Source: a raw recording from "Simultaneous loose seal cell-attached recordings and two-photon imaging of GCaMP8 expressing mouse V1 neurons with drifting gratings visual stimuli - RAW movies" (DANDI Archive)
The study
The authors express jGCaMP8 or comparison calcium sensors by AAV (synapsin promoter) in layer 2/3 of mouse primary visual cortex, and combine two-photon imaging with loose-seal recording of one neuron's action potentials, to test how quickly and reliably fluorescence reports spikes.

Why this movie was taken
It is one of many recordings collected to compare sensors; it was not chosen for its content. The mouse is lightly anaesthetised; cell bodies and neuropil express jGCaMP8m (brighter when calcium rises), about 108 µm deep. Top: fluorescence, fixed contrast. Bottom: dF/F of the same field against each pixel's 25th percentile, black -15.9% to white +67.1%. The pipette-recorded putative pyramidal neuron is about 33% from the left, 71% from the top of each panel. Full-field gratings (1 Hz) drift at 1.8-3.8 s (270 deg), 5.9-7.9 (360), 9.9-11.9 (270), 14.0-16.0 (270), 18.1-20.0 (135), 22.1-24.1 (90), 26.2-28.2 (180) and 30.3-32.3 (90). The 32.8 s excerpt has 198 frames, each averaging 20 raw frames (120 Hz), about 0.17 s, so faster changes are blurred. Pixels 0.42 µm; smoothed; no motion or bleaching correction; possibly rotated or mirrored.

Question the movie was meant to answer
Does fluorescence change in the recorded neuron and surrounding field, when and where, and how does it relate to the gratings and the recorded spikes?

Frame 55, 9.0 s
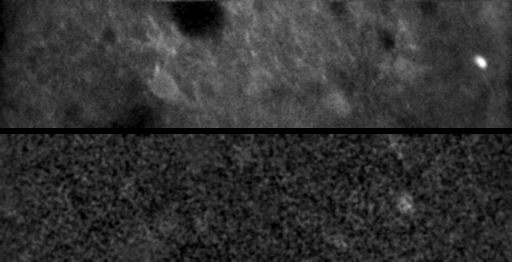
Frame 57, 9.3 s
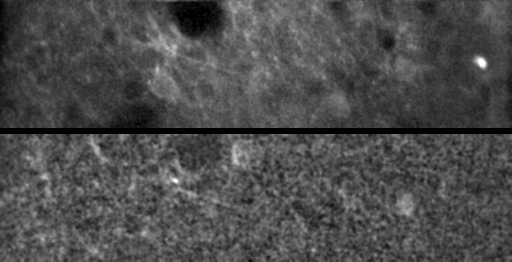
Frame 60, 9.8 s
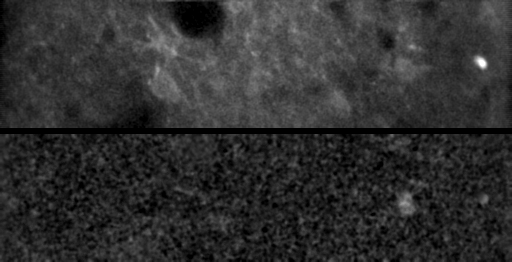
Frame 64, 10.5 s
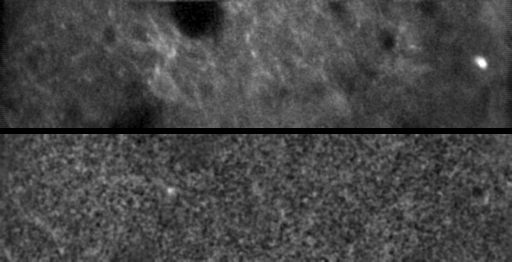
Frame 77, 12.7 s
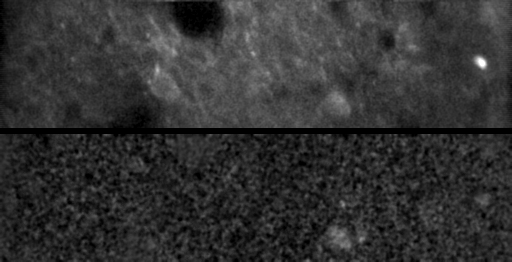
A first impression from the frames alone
The recorded neuron bursts only on trials where the neuropil surges around or after offset. Seen, with pipette data from the notes: the four bursts of four or more spikes (about 8.0, 16.3, 20.9 and 28.1-28.6 s) each accompany a neuropil peak after offset, whereas the first two 270-degree and both 90-degree gratings have no clear later surge and no burst. The apparent four-of-four against none-of-four split suggests an all-or-none network event after stimulus removal, rather than an offset response private to this cell. Established: light anaesthesia favours slow synchronous network activity. Inference: grating offset may sometimes trigger such a state. Eight trials are few.

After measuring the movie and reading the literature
One neuron's bursts coincide with neuropil activity near offset
In one 33-second recording, one mouse visual cortex neuron fired all four of its bursts around the end of a moving pattern on trials when the surrounding tissue was also active, but such activity was no commoner after pattern end than at other times, so the pattern end was not shown to cause it.

The deciding test, other movies of this same cell, could not be run. The test of the causal claim came out against it: neuropil peaks follow 6 of 8 offsets, against 4.8 expected from shifted offsets (p=0.33), and none of five other movies shows an excess.

What is seen is narrower. One neuron fired four bursts in 33 s, and all four lie near a grating offset with neuropil raised. On those trials neuropil more than 25 µm from the soma averages 12 points of dF/F higher at 0.3-0.9 s after offset than on the other four trials (exact p=0.029), and the difference survives beyond 200 px. But two of six post-offset peaks carry no burst, so the first reader's perfect split is wrong. Trial 5 overlaps trial 6, so 'all-or-none' is not shown. First spikes fall at -0.1, 0.0, +0.2 and +0.8 s; two begin at or before offset, too early for an offset-evoked response, an inference limited by 0.1 s rounding.

My earlier account, general coupling to brain state, was too wide. Without the bursts, the cell's seven other spike groups show no significant coupling to neuropil (p=0.19 and 0.13), and no burst accompanies any of 13 neuropil peaks outside the post-offset window. Bursts therefore seem to need timing near offset as well as network activity, or four events mislead. In other cells the pairing is 0 of 3, 0 of 7 and 1 of 2 post-offset peaks. I keep shared, trial-varying activity as the likeliest reading at about 50%; the mechanism is untested, with no LFP.

Could processing produce it? Drift, bleaching, repeated frames and a uniform light leak are unlikely. Spike times are independent of the images. The 0.17 s averaging cannot create the surges but hides whether spikes or neuropil lead. Light from above and below the plane, seen in the vessel, blurs neuropil origin and broadens apparent synchrony. The excerpt, 3,960 of 19,520 raw frames with eight trials, is the main danger: selection of a short stretch and of windows after seeing the data could produce this split, and no eight-trial p can fall below 0.014.

The source paper treats neuropil as contamination; no passage found makes this comparison. The nearest paper opened, PMC5519560, already reports neuropil coherent over at least 200 µm and correlated with distant cells beyond the stimulus, more so under light anaesthesia. What remains new is one cell's pairing of recorded bursts with neuropil around offset.

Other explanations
1. Coincidence and after-the-fact windows, about 20%. For: 4 bursts, 8 trials, minimum p=0.014, peak-coincidence p=0.11, no coupling outside bursts, no general repeat elsewhere. Against: several masks and windows agree; stimulus-matched p=0.0035 and 0.009.
2. Conjunction: late or offset-related drive makes this cell burst only if network activity persists, about 15%. For: 4/6 against 0/13 peaks. Against: two bursts begin at or before offset; not repeated in this cell.
3. Direction or 1-Hz phase tuning shared by cell and neuropil, about 10%. For: 360, 180 and 135 degrees each burst, 90 degrees twice did not. Against: 270 degrees burst in only one of three.
4. All-or-none network event triggered by offset (first reader), about 4%. For: trial 5 dips to -3% and surges. Against: no excess of peaks after offset, graded values, bursts before or at offset, peaks without bursts.
5. Motion, leak or self-contamination, about 1%: checks.

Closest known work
Nearest: PMC5519560 (opened). Same: mouse V1 layer 2/3, gratings, light isoflurane; neuropil noise correlations coherent to at least 200 µm and stronger under anaesthesia; neuropil-to-cell noise correlations (0.18 at 150 µm) exceed cell-to-cell (0.06). Differs: calcium-estimated spikes; no offset analysis in passages read. What is left as new: only the pairing of pipette-recorded bursts with neuropil around offset, in one cell (4 bursts).
PMC9950142 (opened): two-photon neuropil reports Up/Down states with LFP under anaesthesia; somatosensory cortex, no visual stimulus in passages read.
PMC9722264 (opened): sensory-evoked, often all-or-none slow waves with refractory period; deeper isoflurane, flashes.
PMC3504086 (opened): V1 visual bursts with a long second component not coupled to stimulus offset; deep isoflurane.
PMC4537103 (opened): late slow depolarisation after a grating flash; awake.
PMC7224697 (abstract only): neurons differ in population coupling.

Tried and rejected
- My earlier reading that small spike groups away from offset also follow neuropil: rejected. Groups under 4 spikes, n=7: p=0.19 (rise), 0.13 (level). Other movies, same subset, trial-matched rise and level: other5 0.67, 0.86; other2 0.47, 0.07; other4 0.18, 0.60.
- All spike groups in other movies, trial-matched rise and level: other5 0.57, 0.67; other2 0.16, 0.02; other4 0.07, 0.22.
- Burst within 0.75 s before a neuropil peak, circular shift: other5 1/6, p=0.77; other2 4/4, p=0.16; other4 2/2, p=0.04.
- Offset-triggered surge: no excess at prominence 3, 5 or 8 in 6 of 6 movies.
- Neuropil during grating: no prediction. Draw-up at 0.15-1.2 s p=0.13; post-offset maximum p=0.11; draw-up from -0.5 s p=0.029; time to fall below 3% p=0.014, post hoc.
- The 1.2-1.9 s window was discarded (no data for the last trial). A check failed (missing module), rerun as a check.

